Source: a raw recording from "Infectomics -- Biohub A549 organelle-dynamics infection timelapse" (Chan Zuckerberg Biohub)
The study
Live human lung adenocarcinoma A549 cells carrying fluorescent reporters are filmed in 3D on Mantis, a combined label-free and light-sheet microscope, under three conditions: uninfected, dengue virus (MOI 5) and Zika virus (MOI 5), 81 fields each. The collection pairs label-free images with fluorescence to follow cell structures over time.

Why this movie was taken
It is one of many fields of the uninfected control (no virus or vehicle added), not chosen for its content, and may be uneventful. Left: fluorescence, green = CAAX-mScarlet (plasma membrane), magenta = H2B-IFP (nucleus). Right: label-free phase of the same field, one plane. There are 11 frames, 120 min apart, from 5 h to 25 h after the other wells were infected (taking the archive's 'hours post perturbation' as the first frame); 0.260 µm per pixel. Fluorescence is a projection that may not span the cells' whole depth, shown with gamma 0.7 and fixed contrast; the brightest parts can saturate. Bleaching, drift and focus are not corrected. Fields of one well can overlap, so they are not independent replicates.

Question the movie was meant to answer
How do the shape, arrangement, number and nuclei of uninfected cells behave over these 20 h, as a comparison for the infected wells?

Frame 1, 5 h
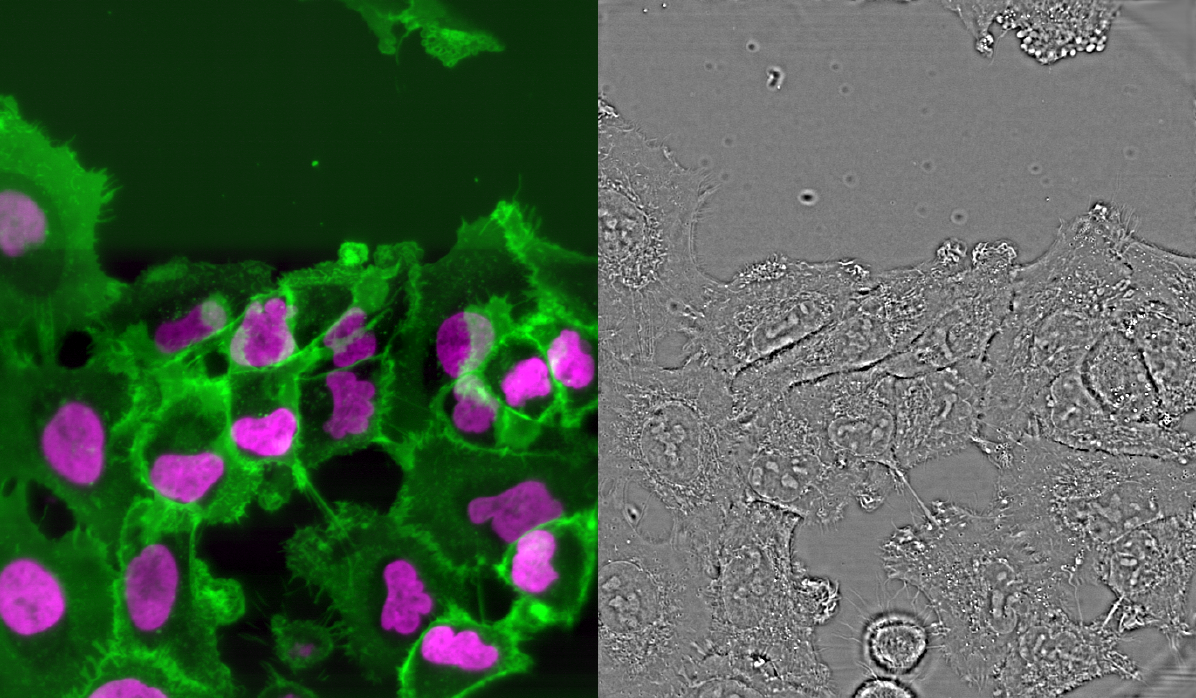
These A549 cells, a lung adenocarcinoma line of alveolar epithelial origin, form a flat, incomplete sheet whose members adhere to the substrate and one another, crawl by actin-driven protrusion, and divide. CAAX-mScarlet, lipid-anchored to the inner face of the plasma membrane, reports cell outlines and protrusions; H2B-IFP, built into nucleosomes, reports nuclear shape and chromatin condensation. With no virus added, the cells show how shape, spreading and number change by themselves, the baseline for judging dengue or Zika effects.

At 5 h the sheet is well spread but has open substrate to occupy: a large cell-free area borders it, and smaller gaps remain inside. Cells at these edges bear fine membrane spikes, filopodia or retraction fibres, while crowded neighbours meet along bright, partly overlapping borders. Nearly all nuclei hold decondensed interphase chromatin, with nucleoli clear in phase. Several are indented or lobed, probably reflecting this line's irregular nuclei and local crowding; pale patches over some may be membrane lying above or below them in the projection. Knobbly membrane clusters at the free edge could be blebs or debris. Two round cells sit near the lower gap, one ringed by fine fibres; they may be entering mitosis, poorly attached or dying, and the faint H2B signal there cannot decide.

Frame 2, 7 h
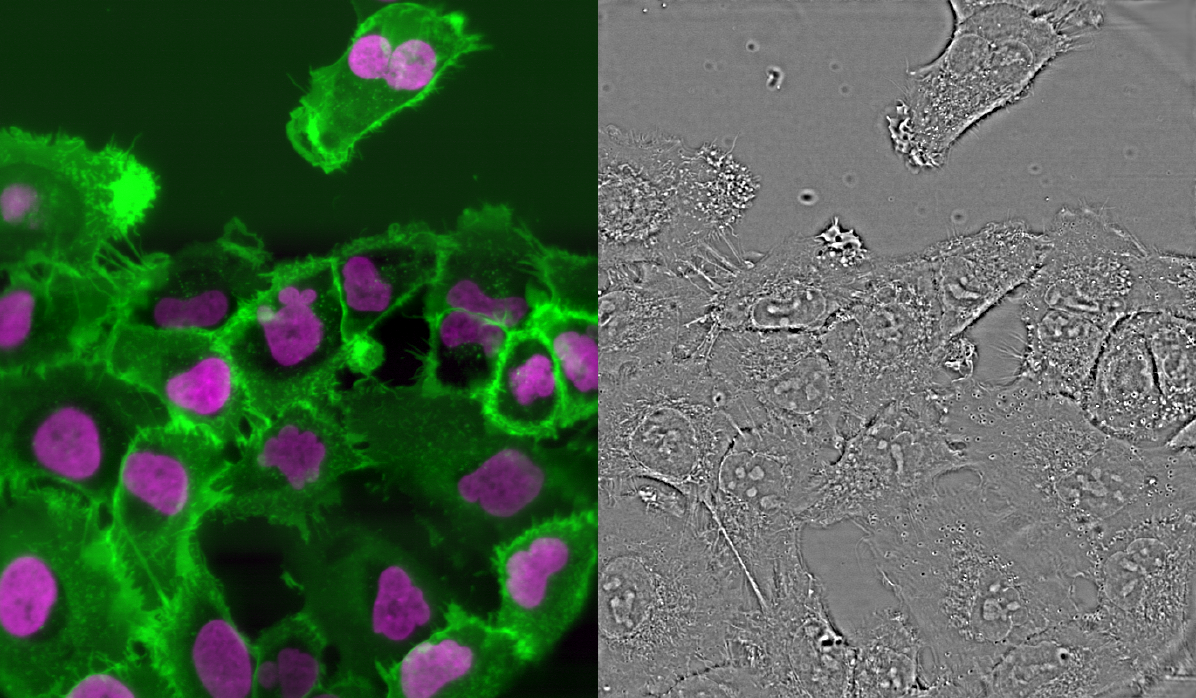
The sheet is rearranging through crawling and spreading rather than visible division: no nucleus shows condensed mitotic chromatin. A cell barely in view at 5 h has advanced across the open substrate toward the sheet. Its broad, folded membrane front suggests a ruffling lamella, probably driven by Arp2/3-dependent actin assembly. Two touching nuclei lie within its outline, so it is probably binucleate, perhaps after failed cytokinesis, although closely apposed daughters remain possible.

Within the sheet, cells have spread over one gap while a new one has opened between neighbours nearer the free edge, showing that contacts are remodelled rather than simply tightened. The left-hand edge cell has piled up membrane in a spiky protrusion, with fine strands toward its neighbour.

The ringed round cell is gone; a flattened cell with a dim nucleus occupies its place, favouring respreading over death, though identity is uncertain across two hours. One budded nucleus appears to keep its lobes while its cell moves, so that shape is not momentary squeezing.

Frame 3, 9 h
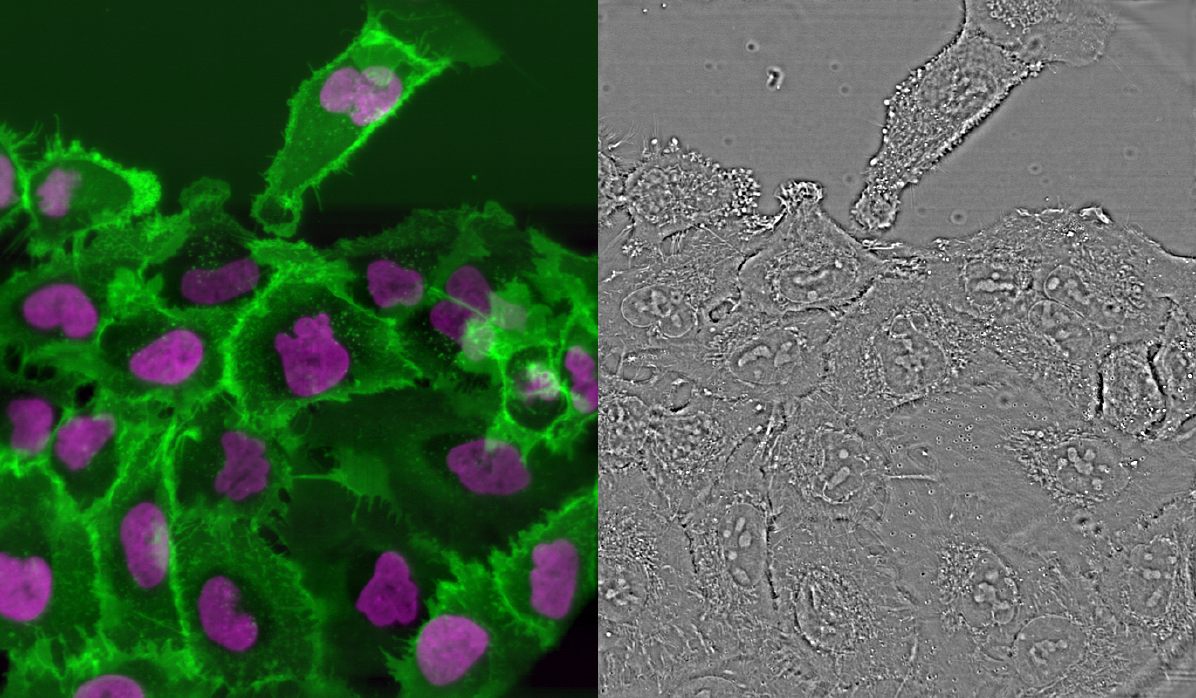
The sheet is closing up as its cells spread: both large internal gaps at 7 h are now covered, leaving narrow slits crossed by fine membrane fibres. This faint CAAX coverage fits thin lamellae extending over substrate and probably beneath neighbours. A fan of membrane on a straight stalk beside one scalloped nucleus may be a protrusion or a retracting contact.

The incoming cell has elongated. Its tip advanced roughly 17 µm and nearly touches the sheet, while its nuclei moved about 10 µm, so the front is outrunning the cell body. The broad ruffle has narrowed to a small one. The paired nuclei travel together and now overlap, still favouring one binucleate cell.

At the left, two smaller interphase nuclei lie side by side where one large nucleus sat, so a division may have finished unseen between frames; a neighbour entering the field could look the same. The budded nucleus keeps its lobes, supporting a stable shape.

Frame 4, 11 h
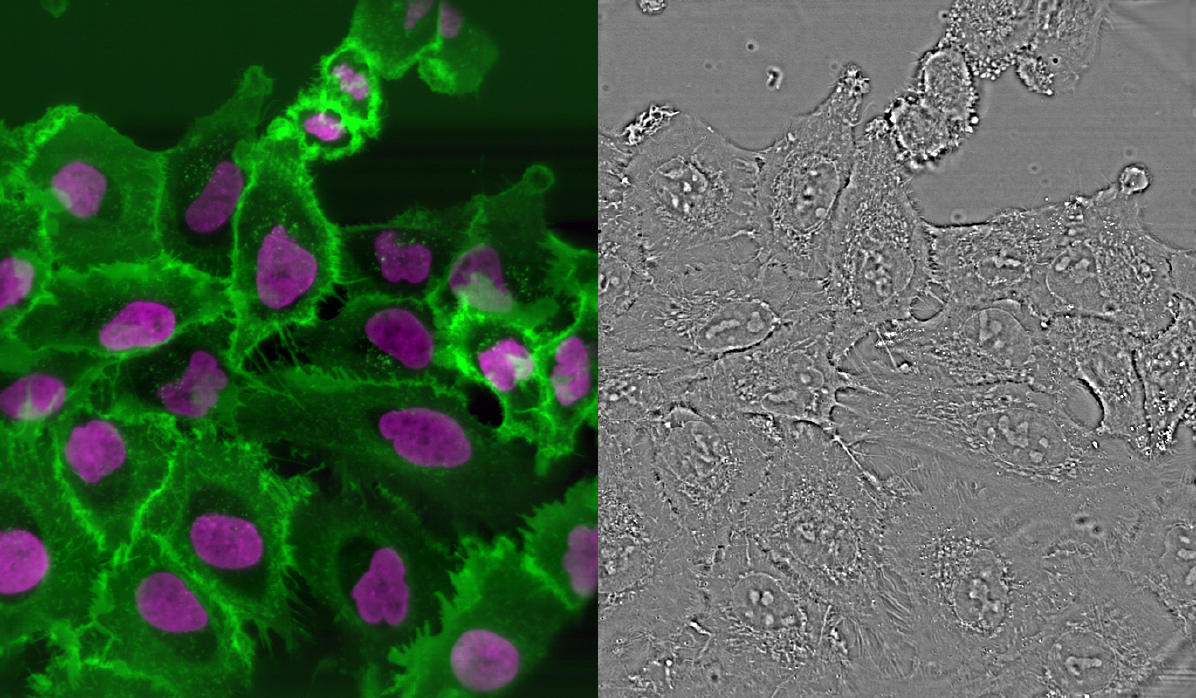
The incoming cell has probably divided between frames. Where its body lay, two small rounded cells now sit pressed together, each with compact, bright H2B chromatin less than half an ordinary nucleus's area and a thick, knobbly CAAX rim. That fits daughters in telophase or very early G1, before chromatin fully decondenses and the cells respread. The parent could have been binucleate, or have had one deeply lobed nucleus. Dying cells, or a retreat by the parent to the two-nucleus cell at the top border, remain possible.

The sheet meets the pair because the cell with the budded nucleus has crawled forward, its nucleus moving about 24 µm, and several neighbours have advanced the same way by about 10 to 25 µm, so the front is moving as a group. That cell trails taut retraction fibres across reopened gaps, evidence that adhesions behind it resist its pull. Its nucleus is smoother, with one small bud left, so my earlier view of stable lobes was too strong. The left edge cell has flattened from a spiky ridge into a broad lamella.

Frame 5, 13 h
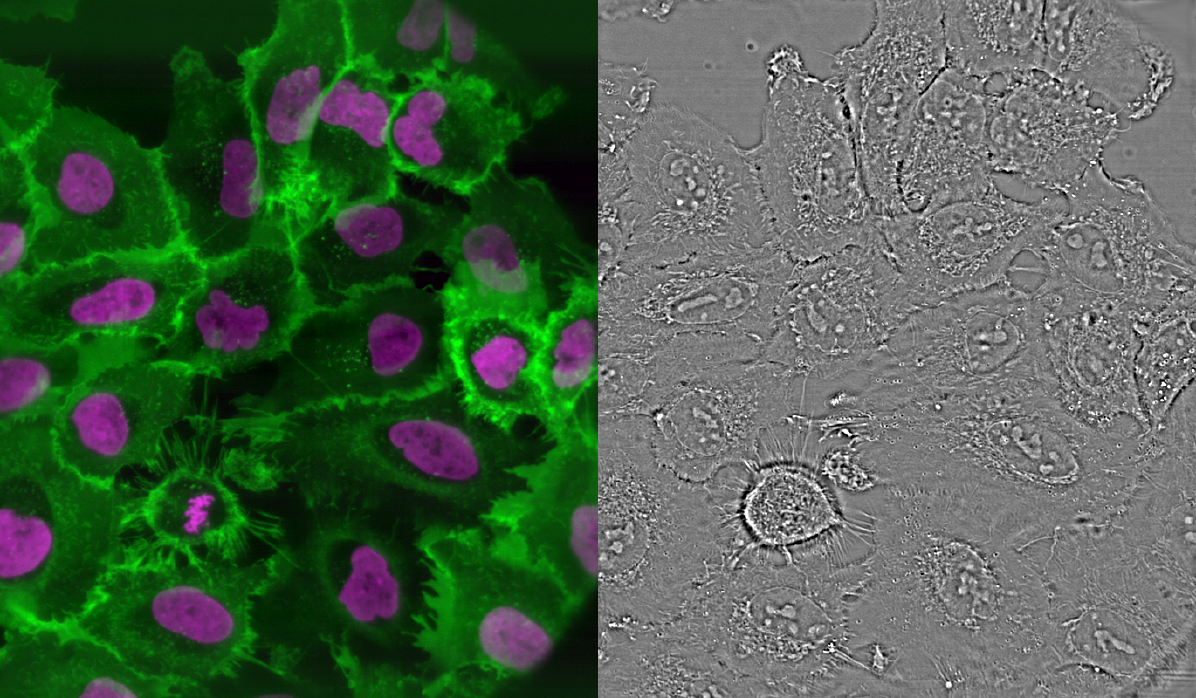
The pair at the upper edge has come out of mitosis and respread, confirming division over death. Their H2B chromatin has loosened into larger interphase nuclei, the thick CAAX rims have flattened into lamellae, and the two cells share a border. Both nuclei are deeply lobed, perhaps because their envelopes re-formed around unevenly spread chromosomes, or because the parent's nucleus was already abnormal.

A second division is under way lower in the sheet, this time caught in the act. A flat cell has rounded up, its chromatin condensed into a ragged bar: late prometaphase or metaphase. Fine retraction fibres radiate from it, probably holding it to its old adhesions while the spindle forms.

The formerly budded nucleus has probably moved about 43 µm upward beside the daughters; a small bud still on its upper end supports the match. The lobed-nucleus cell behind has moved into the vacated space. Migration and daughter spreading thus close much of the open edge.

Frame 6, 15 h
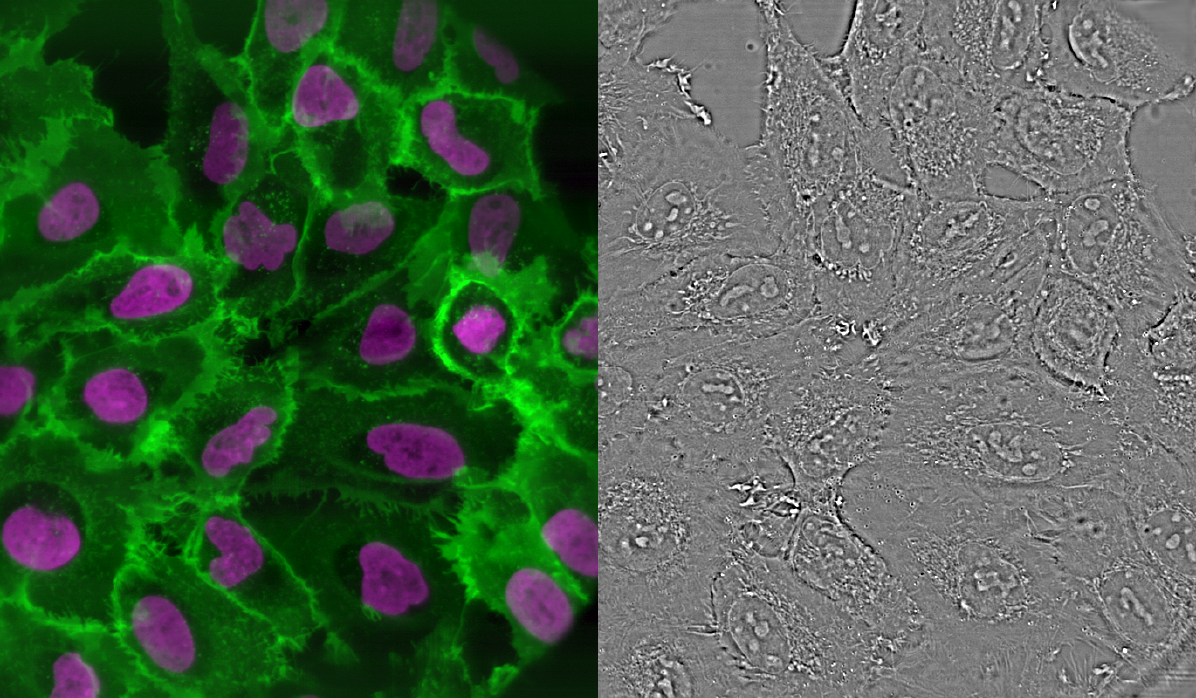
The dividing cell has finished mitosis: two flattened cells, each with an interphase nucleus, replace its rounded body. H2B chromatin has gone from a condensed bar to one elongated, lobed nucleus and one deeply notched nucleus, about 29 µm apart, so anaphase, cytokinesis and much respreading fit within two hours. The daughters still touch at a narrow waist with fine membrane strands. They do not lie across the earlier plate as division along its axis would predict, so they probably moved or the plate later turned. A second pair with misshapen nuclei makes uneven envelope reassembly likelier, though an inherited abnormality remains possible.

The lobed-nucleus cell has crawled about 23 µm upward, and a small fibre-fringed gap has opened behind it. One upper daughter's nucleus has smoothed; the other has become bean-shaped. The touching nuclei at the top border now lie well apart on either side of a membrane border, so they were probably neighbours rather than one binucleate cell. The compact cell at the right has a tighter CAAX rim and bright H2B, but its nucleus remains interphase-like in phase; mitotic entry is only possible.

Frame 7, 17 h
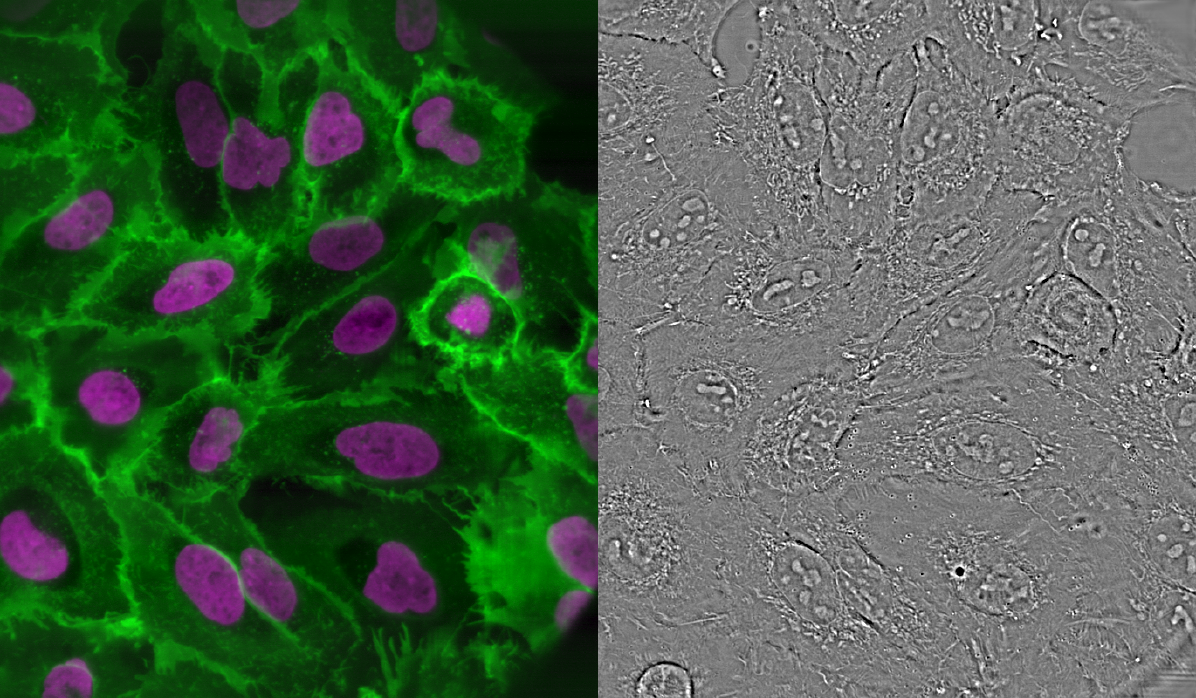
The sheet is closing its remaining gaps by migration. The left edge cell's lamella has met the sheet, leaving only a small notch of the upper channel open, and neighbours have covered most of the central and upper slits. The lobed-nucleus cell has crawled about 21 µm further upward and its nucleus now abuts an elongated neighbour's.

The lower daughters have moved apart, their nuclei now about 40 µm from each other, and the waist between them is no longer distinct. The notched one appears smoothly oval beside another cell's nucleus, while its sister is shorter and less lobed. Both suggest that some post-mitotic misshaping is temporary. The bean-shaped upper daughter nucleus has instead narrowed into a dumbbell, so recovery is uneven.

The compact right-hand cell has not entered mitosis: its bright nucleus has shrunk slightly without forming a plate. Crowding, rounding or early death could explain this. At the lower edge, a sharply bordered round body in phase overlaps a nucleus, possibly a cell starting to round up.

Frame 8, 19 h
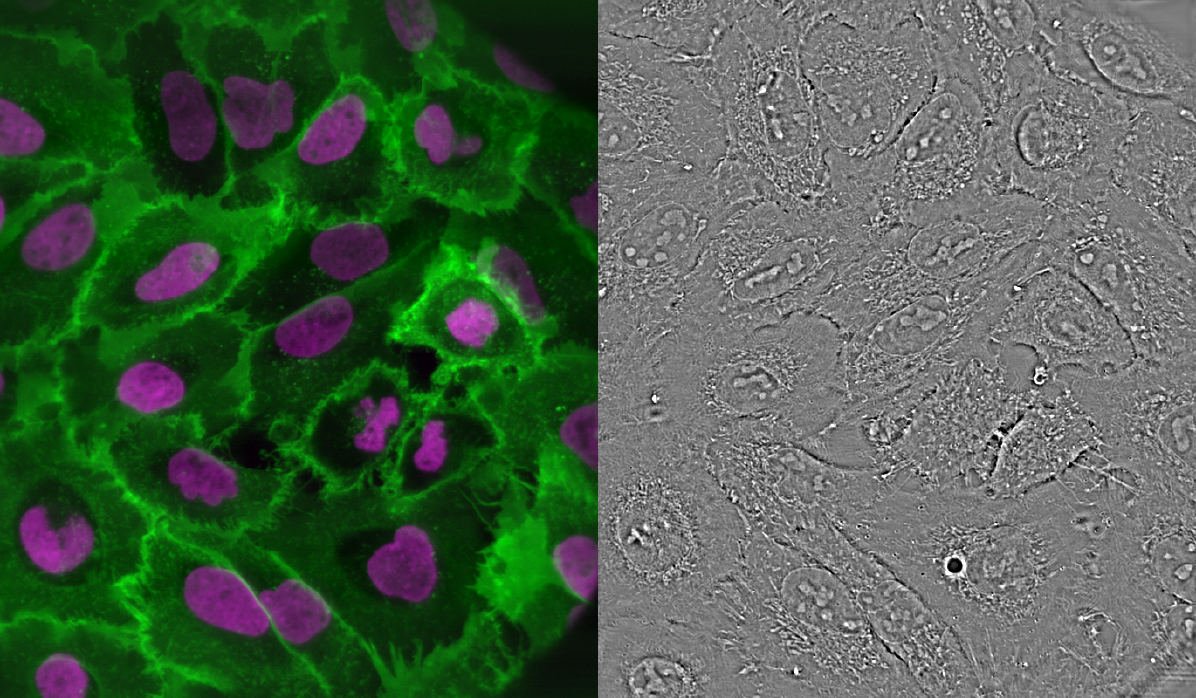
A third cell has divided, completing mitosis between frames. At 17 h it was flat with one large oval nucleus; now two smaller cells share a border in its place, each with compact, bright, misshapen H2B chromatin, the nuclei about 16 µm apart. They are probably in early G1, still decondensing and respreading. One nucleus has a deep cleft and a fainter side lobe, perhaps from uneven envelope re-formation or a missegregated chromosome. Because the parent's nucleus was fairly smooth, at least some of this irregularity arises at division.

Two new holes crossed by membrane strands flank the daughters, probably opened as the parent rounded up and withdrew. Elsewhere, cells advancing into the upper right have covered most of the remaining open edge.

Misshaping is neither steadily repaired nor confined to fresh daughters. The second division's upper daughter, less lobed at 17 h, is scalloped again, and a large, flat interphase cell at the left border has a deep cleft in its nucleus with no division seen, perhaps pressed in by cytoskeleton or organelles.

The compact right-hand cell has spread, with a slightly larger nucleus, weakening early death. The lower-edge cell remains interphase, so its suspected rounding has not led to visible mitosis.

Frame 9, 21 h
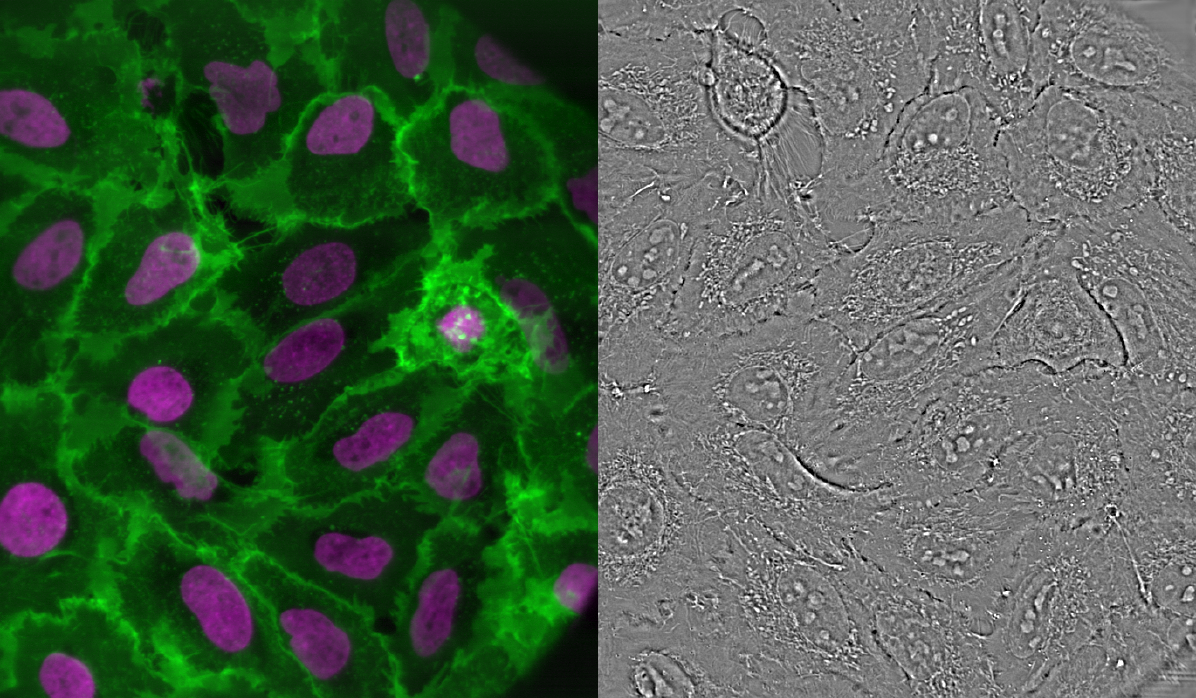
Another cell has rounded up in the upper left of the sheet, probably entering mitosis. Its flat body and elongated nucleus at 19 h have become a refractile sphere in phase, tethered by a fan of retraction fibres across a newly bared gap. Only a small, ragged H2B patch remains, probably because the raised cell lies largely outside the projected depth. A bulge on its far side keeps detachment or death possible.

The third division's daughters have respread. Their nuclei have enlarged, dimmed and smoothed, and now lie about 22 µm apart, while the flanking holes are mostly covered. The deep cleft and side lobe are gone, favouring temporary reassembly irregularity over a missegregated chromosome. The dumbbell nucleus from the first division has also filled out, about ten hours after that mitosis, and the cleft left-border nucleus is now a smooth disc.

Lower down, two smaller nuclei about 26 µm apart, with a membrane border between them, replace one large heart-shaped nucleus. This suggests another unseen division, though a neighbour could have crawled in. The compact right-hand cell's nucleus is slightly smaller beneath bright CAAX spots, perhaps ruffles or internal membranes. Stress is again possible, but phase still shows it attached and flat.

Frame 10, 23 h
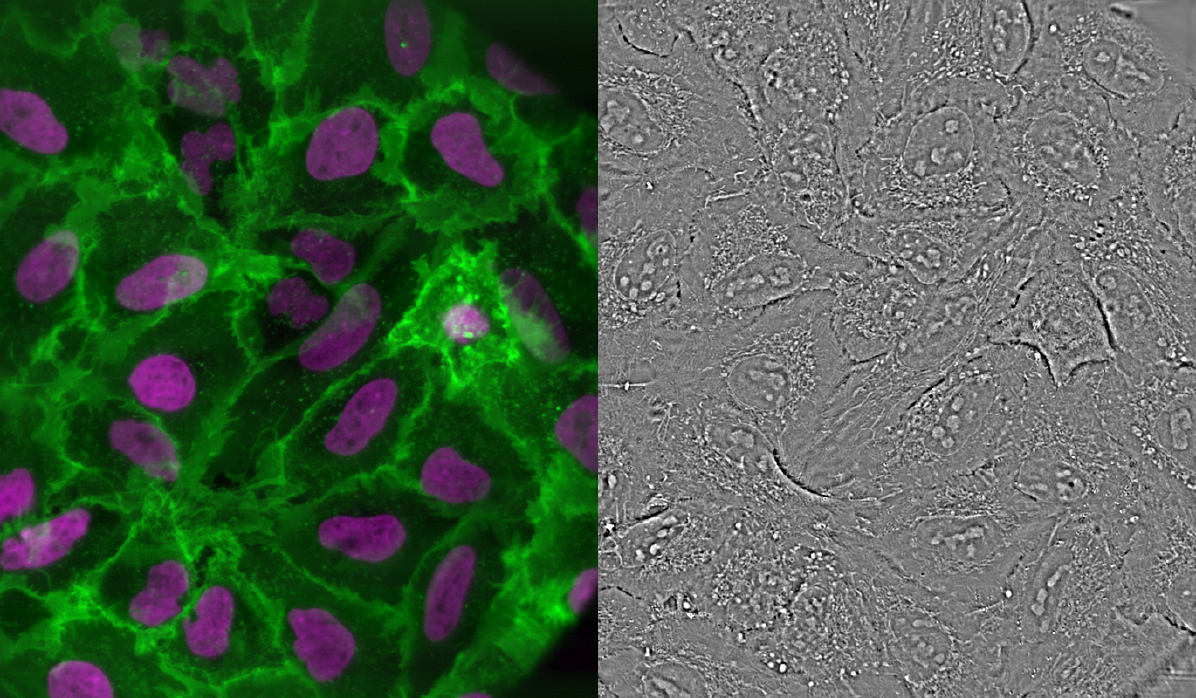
Several divisions cluster in this interval, all completed between frames. In the centre, one oval nucleus has been replaced by two smaller, indented ones about 15 µm apart, with a new membrane border between them. Lower left, two bean-shaped nuclei flanking a spiky membrane seam, also about 15 µm apart, replace another large oval nucleus. At the left border, two nuclei replace the smooth disc, so a division is likely there too, though a neighbour could have entered; the one fully in view is bright and carries small rounded buds at its outer end. These misshapen nuclei fit early G1, as envelopes and chromatin are still recovering. The buds could be blebs or chromosomes left outside the main nucleus.

The rounded upper-left cell has flattened and its bared gap is covered, arguing against death. Dim, irregular nuclei now lie on either side of the lobed neighbour, about 33 µm apart, so the cell probably divided, but matching them is uncertain. Such clustering may be chance or partly shared cell-cycle timing.

The compact right-hand cell stays attached with a small nucleus; its CAAX spots now extend beyond the nucleus, making internal membranes such as endosomes likelier than ruffles.

